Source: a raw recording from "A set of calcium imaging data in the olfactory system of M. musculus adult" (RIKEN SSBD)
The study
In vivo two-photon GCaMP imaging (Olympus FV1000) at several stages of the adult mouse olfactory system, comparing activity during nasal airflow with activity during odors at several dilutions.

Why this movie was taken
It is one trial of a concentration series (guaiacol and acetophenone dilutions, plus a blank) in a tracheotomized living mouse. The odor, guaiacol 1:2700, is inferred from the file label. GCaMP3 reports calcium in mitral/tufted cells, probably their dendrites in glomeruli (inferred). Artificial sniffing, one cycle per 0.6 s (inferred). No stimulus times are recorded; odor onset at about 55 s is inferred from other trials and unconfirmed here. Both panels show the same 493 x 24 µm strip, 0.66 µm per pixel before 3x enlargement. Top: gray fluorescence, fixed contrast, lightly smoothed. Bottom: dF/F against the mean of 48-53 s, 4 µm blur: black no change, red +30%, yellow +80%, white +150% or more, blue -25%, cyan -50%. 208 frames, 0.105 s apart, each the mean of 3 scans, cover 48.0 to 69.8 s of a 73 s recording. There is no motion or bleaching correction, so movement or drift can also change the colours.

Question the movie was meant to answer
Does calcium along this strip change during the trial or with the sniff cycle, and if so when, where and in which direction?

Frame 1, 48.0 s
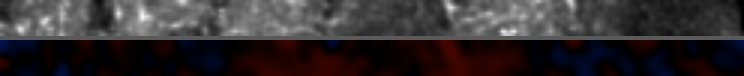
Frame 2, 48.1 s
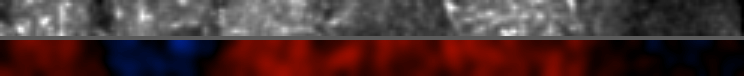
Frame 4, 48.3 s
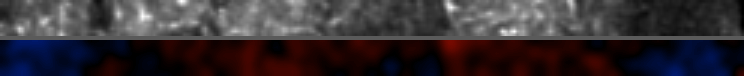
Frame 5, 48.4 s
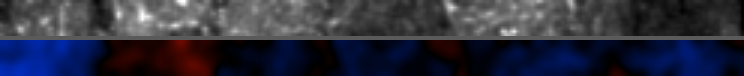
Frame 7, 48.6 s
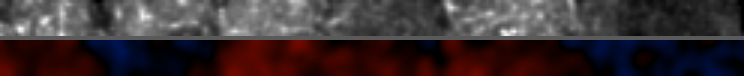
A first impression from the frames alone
Two neighbouring glomerular patches keep opposite sniff timing before, during and after the presumed odor. Seen: the 70 µm patch is low when the end patch is high and high when it is low (48.1, 48.4, 51.7, 52.3, 62.8 and 69.8 s). The switch is confined to each patch's own borders, and the measured lag is about 0.25-0.3 s in a 0.6 s cycle. Known: mitral/tufted cells of different glomeruli can differ in preferred sniff phase, and many sensory neurons respond to airflow. Inference: because the timing survives a strong odor elsewhere and large changes in the end patch's mean level, it looks like a property of each glomerulus's input or local circuit rather than a by-product of the odor. Candidates are airflow-inhibited versus airflow-excited sensory input, input tied to exhalation-like flow, or delay by periglomerular inhibition. A fixed delay and a true half-cycle phase cannot be told apart at one sniff rate.

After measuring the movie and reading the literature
One glomerulus follows sniffs in opposite rhythm
In one mouse's olfactory bulb, a single input zone brightened while its six measured neighbouring regions dimmed in each artificial sniff cycle before odor in five of five recordings, but a strong smell broke this timing in the one trial where it drove that zone hard.

What causes the opposite rhythm cannot be tested in these files: there is no second color channel, no airflow trace, only one sniff rate and no view of sensory axons. The rhythm itself is clear.

Each patch in this strip is probably one glomerulus filled with mitral/tufted dendrites. With air drawn through the nose every 0.6 s, most of the strip brightens and dims together. One patch, about 65-70 um wide, does the reverse. In the main movie it lags the end patch by 168 deg before odor, 154 during and 167 after. At baseline the sign flips at its borders in all five movies, and every pixel inside is reversed. It is 128-180 deg from each of six other regions in 30 of 30 baseline comparisons. So the reader's observation holds, with one correction: the end patch is ordinary and the 70 um patch is the exception. All five movies come from one mouse.

Movement probably does not explain it. Removing in-plane shift takes away 27-44% of the patch's rhythm but hardly changes its phase. Axial movement remains untested. Averaging three scans acts on all patches alike and cannot reverse one.

The reader's larger inference, that timing belongs to the glomerulus whatever the odor, is only partly supported. Relative to the end patch it holds in four of five movies. But the three guaiacol trials and the blank barely or weakly drove this patch. Acetophenone 1:100, the one odor that drove it hard, shifted it by about 130 deg; it then returned near its own default. Even with guaiacol, its separation from the right-hand regions narrowed to 80-118 deg during odor, because those regions shifted. The blank-labelled file also contains an unexplained response in the end patch.

The wave shape leans towards a delayed pulse over a mirror image: 13 of 15 values do so, but two do not and up to 20% of bootstraps disagree. Delay, local inhibition, and mitral versus tufted composition all remain open.

In the acetophenone trial another glomerulus reversed afterwards, until the movie's end. That is one event in five trials, with possible residual odor and a less stable image.

The nearest paper I opened, PMC7378796, reports sniff-locked calcium without odor and diverging mitral and tufted phases. The likely source, Iwata et al. 2017, was not readable; from memory it covers glomerulus-specific airflow phase and odor-evoked shifts. What remains is a clean, repeatable example of a known kind of timing diversity, plus one unrepeated reversal.

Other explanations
1. Movement, focus or blood-flow artefact (about 5-8%). For: no second channel; axial movement untestable; regression removes 27-44% of P70's rhythm. Against: phase hardly changes, dark and bright pixels agree within 8 deg, signs follow patch borders, the gap modulates little, and in-plane correction leaves acetophenone phases unchanged.
2. Phasic inhibition at one sniff phase (about 30%). For: near half-cycle lag; two of 15 harmonic values. Against: the other 13, a weak test with a slow indicator.
3. Mitral- versus tufted-dominated signal in P70. Known cell-type phase differences (PMC7378796) make it possible; not testable; can overlap with 2.
4. Late sensory input or exhalation-like flow. Not testable here.
5. By-product of odor. Against: present before the presumed odor in 5 of 5 trials and throughout the blank-labelled file. Caution: in that file End rises at 55.7 s (mean +30%), so it may contain a valve, flow or residual-odor stimulus, or be mislabelled.
6. Processing. Each frame averages 3 scans (0.105 s, 63 deg of the cycle), and one optical plane is shown, not a projection. Averaging is identical for all patches, so it cannot reverse one of them; it does weaken the second harmonic. The color baseline is not involved, as I used the gray panel. The 48-69.8 s excerpt prevents testing longer recovery.

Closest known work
Nearest opened: PMC7378796 (passages). Same: sniff-locked calcium without odor, with a spread of phases in sensory terminals and diverging mitral and tufted phases under anesthesia. Differs: terminals and identified somata, not neighbouring mitral/tufted glomerular patches at one artificial rate. Left as new relative to it: one patch consistently opposite to its neighbours, with an odor-dependent break.
PMC6597857 (opened passages): 21 of 231 superficial tufted and 2 of 89 mitral cells were suppressed by clean-air inhalation. Same: opposite polarity without odor. Differs: single cells, 0.25 Hz.
PMC3610170 (opened passages): respiration-locked GCaMP2 signals in clean air; the passages read concern area averages.
PMC13116878 (opened for phase terms): stable glomerulus-specific basal activity; only the Iwata citation matched.
Iwata et al. 2017: not opened, no PMC id found; probably covers the general finding.

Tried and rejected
Duplicated frames, saturation: none of note. In-plane motion: tested; it lowers amplitude but keeps the antiphase. Vessel or edge origin: the gap modulates little and all P70 pixels are reversed. The two-patch framing: replaced by one outlier. Timing that survives strong odor: fails in acetophenone 1:100. My first wording that the harmonic clearly disfavours inhibition was too strong; three references and a bootstrap make it only a lean. My first wording that P70 is always opposite to all neighbours is limited to baseline. Not possible here: axial movement, absolute inhalation phase, changing sniff rate.

